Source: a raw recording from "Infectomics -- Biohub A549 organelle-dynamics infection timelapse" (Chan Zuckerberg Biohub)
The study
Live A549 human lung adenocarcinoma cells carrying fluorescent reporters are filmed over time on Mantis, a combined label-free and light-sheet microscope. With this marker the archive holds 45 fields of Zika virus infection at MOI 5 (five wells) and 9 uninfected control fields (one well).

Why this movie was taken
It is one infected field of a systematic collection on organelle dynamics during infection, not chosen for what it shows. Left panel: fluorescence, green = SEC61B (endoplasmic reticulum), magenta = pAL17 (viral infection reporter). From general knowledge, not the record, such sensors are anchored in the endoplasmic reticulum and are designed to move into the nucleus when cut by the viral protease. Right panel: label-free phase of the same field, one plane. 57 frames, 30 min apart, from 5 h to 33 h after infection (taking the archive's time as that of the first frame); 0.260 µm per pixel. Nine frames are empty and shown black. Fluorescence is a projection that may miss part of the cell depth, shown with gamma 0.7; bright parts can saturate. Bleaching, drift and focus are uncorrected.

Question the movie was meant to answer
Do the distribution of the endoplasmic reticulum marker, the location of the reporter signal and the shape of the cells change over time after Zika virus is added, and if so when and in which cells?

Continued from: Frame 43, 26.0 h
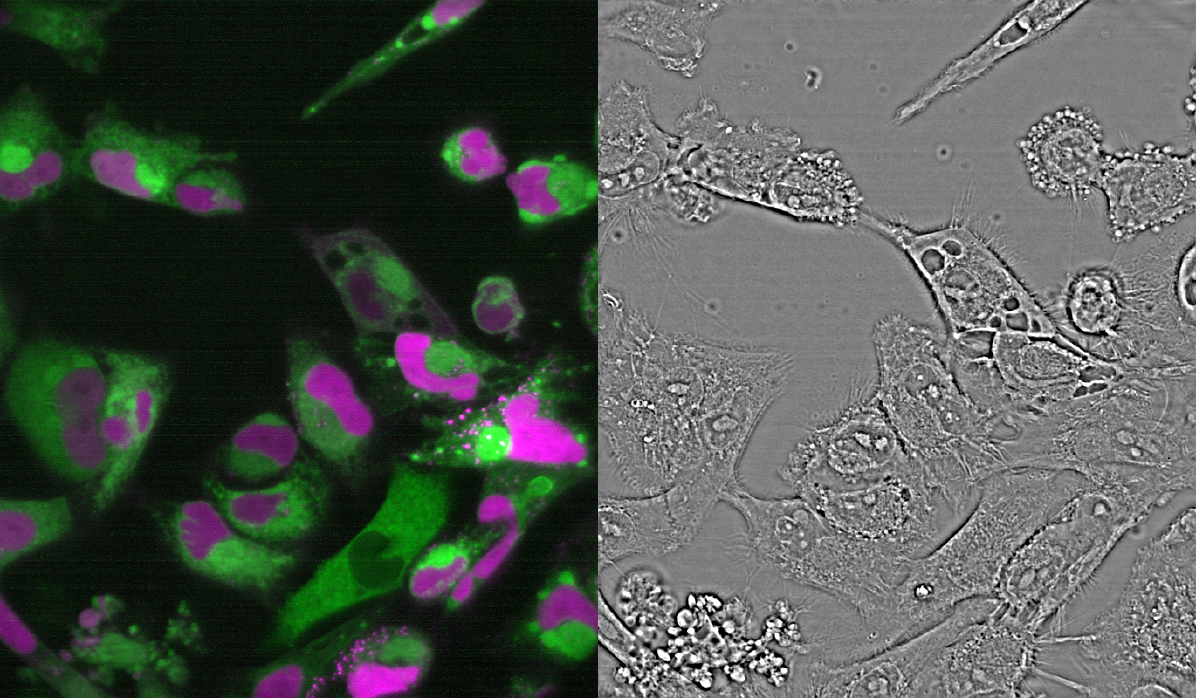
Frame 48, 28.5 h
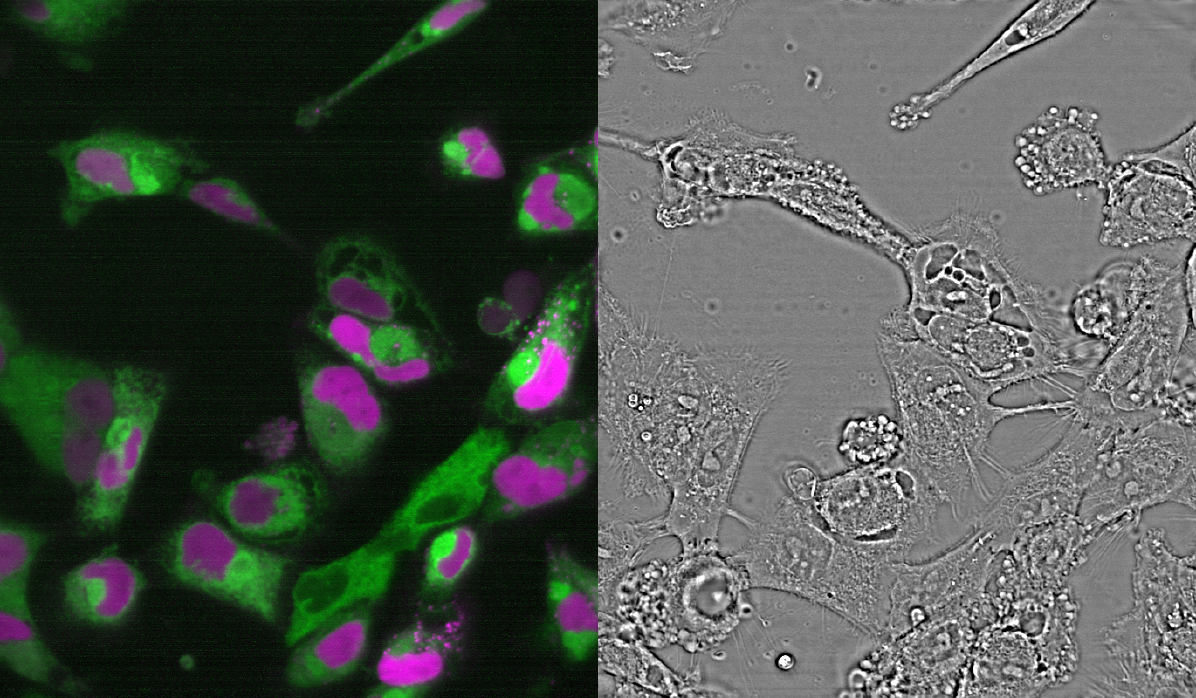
The flat ER-rich cell divides, so its notched nucleus at 26.0 h was probably deformation just before mitosis, not late viral remodelling. It rounds smoothly by 26.5 h, two daughters lie apart by 27.0 h, and both spread with diffuse SEC61B. They look uninfected or not yet remodelled; only the ER supports this, because neither mother nor daughters carry detectable pAL17.

The vacuolated cell partly recovers its nuclear contrast: pAL17 refills the nucleus and fades from the cytoplasm by 27.0 h, so import probably resumed after envelope repair, and mitosis without division is not excluded. Its juxtanuclear ER mass opens into a mesh between persistent vacuoles, so such a mass can disperse in a living cell.

Death continues nearby. A small cluster cell shrinks by 27.5 h, then collapses into blebs with little SEC61B by 28.0 h; its neighbour develops peripheral vacuoles but keeps nuclear pAL17. The earlier remnant balloons a pAL17-containing bleb, as in late membrane failure.

The brightest cell retracts by 28.5 h, its nucleus bending into a crescent around the persistent ER ball.

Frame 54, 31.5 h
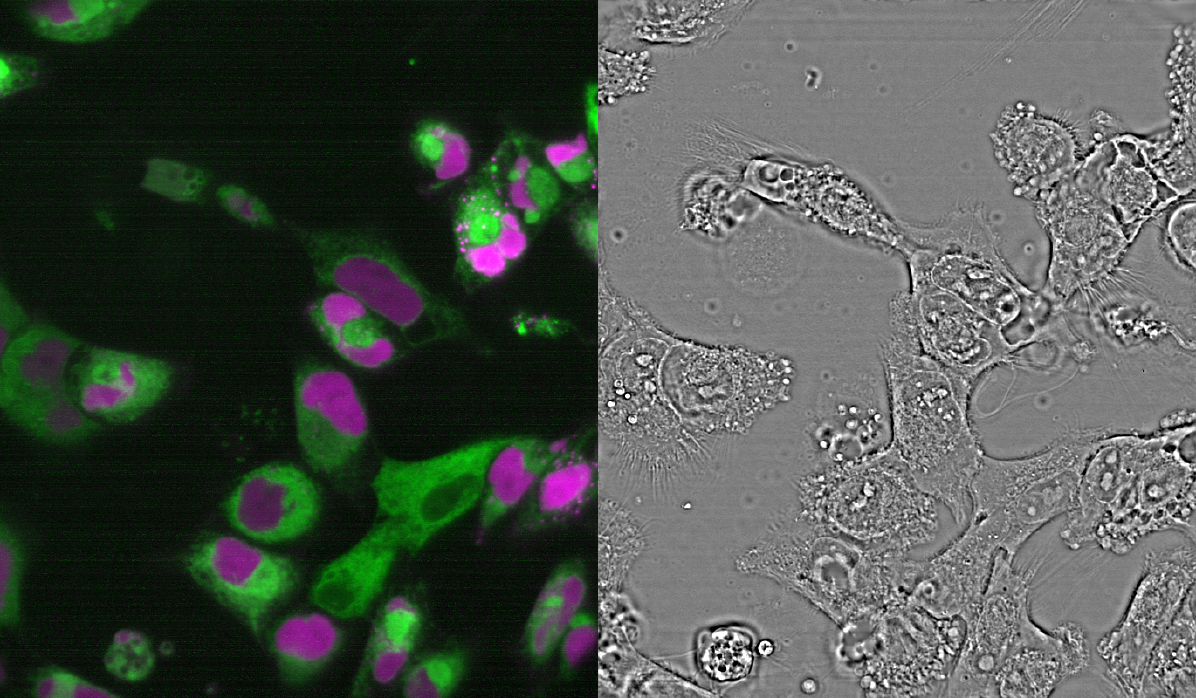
The vacuolated cell recovers further, which argues against committed paraptosis. Its vacuoles shrink and most are gone by 30.5 h, leaving a fine SEC61B mesh, while its nucleus more than doubles in area, from about 100 to 220 µm², and its pAL17 concentration does not dilute but rises slightly. Relief from vacuole pressure and cell flattening could expand it; mitotic exit without division remains possible.

Its tethered neighbours fare worse. The outer cell blebs for hours but keeps nuclear pAL17 through 31.0 h; by 31.5 h its body is shrunken and vacuolated, its nuclear pAL17 is gone and SEC61B is faint. Membrane rupture could release the soluble reporter, but membrane-bound SEC61B should stay, so part of the cell may also have lifted out of the imaged depth. Its partner also dims. At lower left, a rounded cell becomes a vacuolated ball with clumped SEC61B by 30.5 h, probably dead, though overlapping cells obscure which one. Older remnants lose pAL17 and leave SEC61B-containing debris.

In the brightest cell, the ER ball survives spreading and renewed retraction as the nucleus becomes lobed around it. The ER-rich daughters keep diffuse ER, so remodelling and death remain cell-specific.

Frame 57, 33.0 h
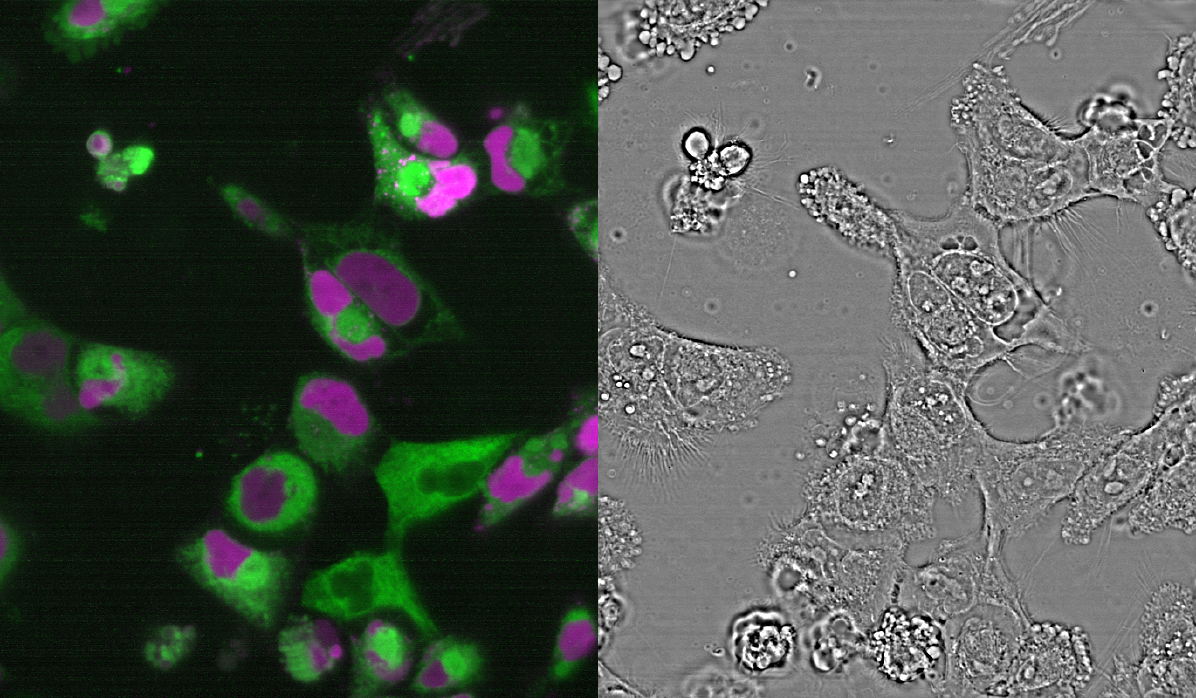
Late death continues beside cells that keep moving. The vacuolated outer cell of the tethered pair breaks from its partner by 32.0 h and shrinks into a blebbed remnant. Its SEC61B condenses into a bright clump, and by 33.0 h some pAL17 sits in a rounded fragment beside it, so membrane-bound ER and part of the reporter survive the collapse. Its partner survives, blebbing and dim. At the lower edge, a spread cell with a bright, smooth nucleus at 32.0 h contracts by 32.5 h and is a blebbed ball with clumped SEC61B by 33.0 h, resembling apoptosis. It had no obvious ER ball, so compaction may not be required for death.

The brightest cell respreads around its persistent ER ball, while its neighbours keep juxtanuclear masses and the ER-rich daughters stay diffuse. At the end pAL17 is still concentrated in the nuclei of nearly all reporter-bearing survivors. Uninfected fields of the same experiment keep it mostly over the ER and show no such ER balls, so both changes are probably viral; individual deaths still cannot be assigned to Zika.

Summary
Zika needs ER membrane for translation, protease processing and replication, so ER layout and a protease sensor can both reveal infection. At 5 h, SEC61B spreads through most A549 cells and pAL17 overlaps it, with dim nuclear signal that uninfected cells also show. Cells migrate and divide throughout. From about 8 to 14 h, cell by cell, pAL17 leaves ER and puncta and concentrates in nuclei. From about 13 to 14.5 h (one lower-edge patch already at 9.5 h), SEC61B gathers into dense juxtanuclear masses, and by 16 to 22.5 h many nuclei are notched, lobed or crescent-shaped around them. In other work Zika does the same, compacting ER beside the centrosome and indenting the nucleus in most cells by 24 h (PMC8699624). Division continues, including in a cell with a dense ER patch (19 to 20.5 h). Blebbing is often reversible, but death-like collapses begin at 16.5 to 17 h, take another cell at 20 h and recur from 24.5 h. At 33 h, survivors keep ER masses and nuclear pAL17 beside blebbed remnants.

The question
Largely answered. Reporter location changes clearly: the pixel correlation of pAL17 with SEC61B falls from about 0.7 at 5 h to 0.5 at 10 h, 0.1 at 14.5 h and just below zero from 20 h. Infected fields from two other wells fall similarly, while three uninfected fields (one well) stay between about 0.5 and 0.75. Followed nuclei cross from below to about twice the cytoplasmic level at different times: by 9.5 h in the pair's ER-rich cell, by 12 h in its neighbours, by 13 h in the large left cell. ER layout changes later and in many but not all cells; the controls examined show occasional lobed nuclei but no dense ER balls. Shape changes occur throughout, and cell coverage falls after about 22 h here but rises in controls, so late retraction and loss are probably infection-linked. Protease cleavage is the likeliest cause of the shift, but without viral staining no single cell or death is proven infected. Saturation, unequal expression and cell turnover limit exact timing.

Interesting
1. Reporter release precedes ER remodelling. In the pair's ER-rich cell, nuclear pAL17 rises from about 8.5 h, an ER patch forms by 13.5 h and the cell collapses at 20 h. The order is well supported, its generality less so. Tracking many cells, with NS3 or dsRNA staining at the end, would test it.

2. ER masses and division coexist. A cell keeps its SEC61B patch into metaphase at 19.5 h, and a daughter has a crescent nucleus around gathered SEC61B by 21 h, so the mass may be inherited or rebuilt quickly. Its viral nature is only probable; histone and dsRNA labelling through mitosis would test it.

3. One cell vacuolates from 23.5 to 24 h, loses nuclear pAL17, regains it by 27 h, disperses its ER mass and clears most vacuoles by 30.5 h while its nucleus more than doubles in area. Envelope leakage and repair, or mitosis without division, could explain this; I am fairly sure of the recovery, unsure of the cause. Lamin and chromatin reporters, plus DNA content, would distinguish them.

The flat ER-rich cell that divides at 26.5 to 27 h keeps diffuse ER, but it carries no detectable pAL17, so only its ER suggests that it escaped infection.

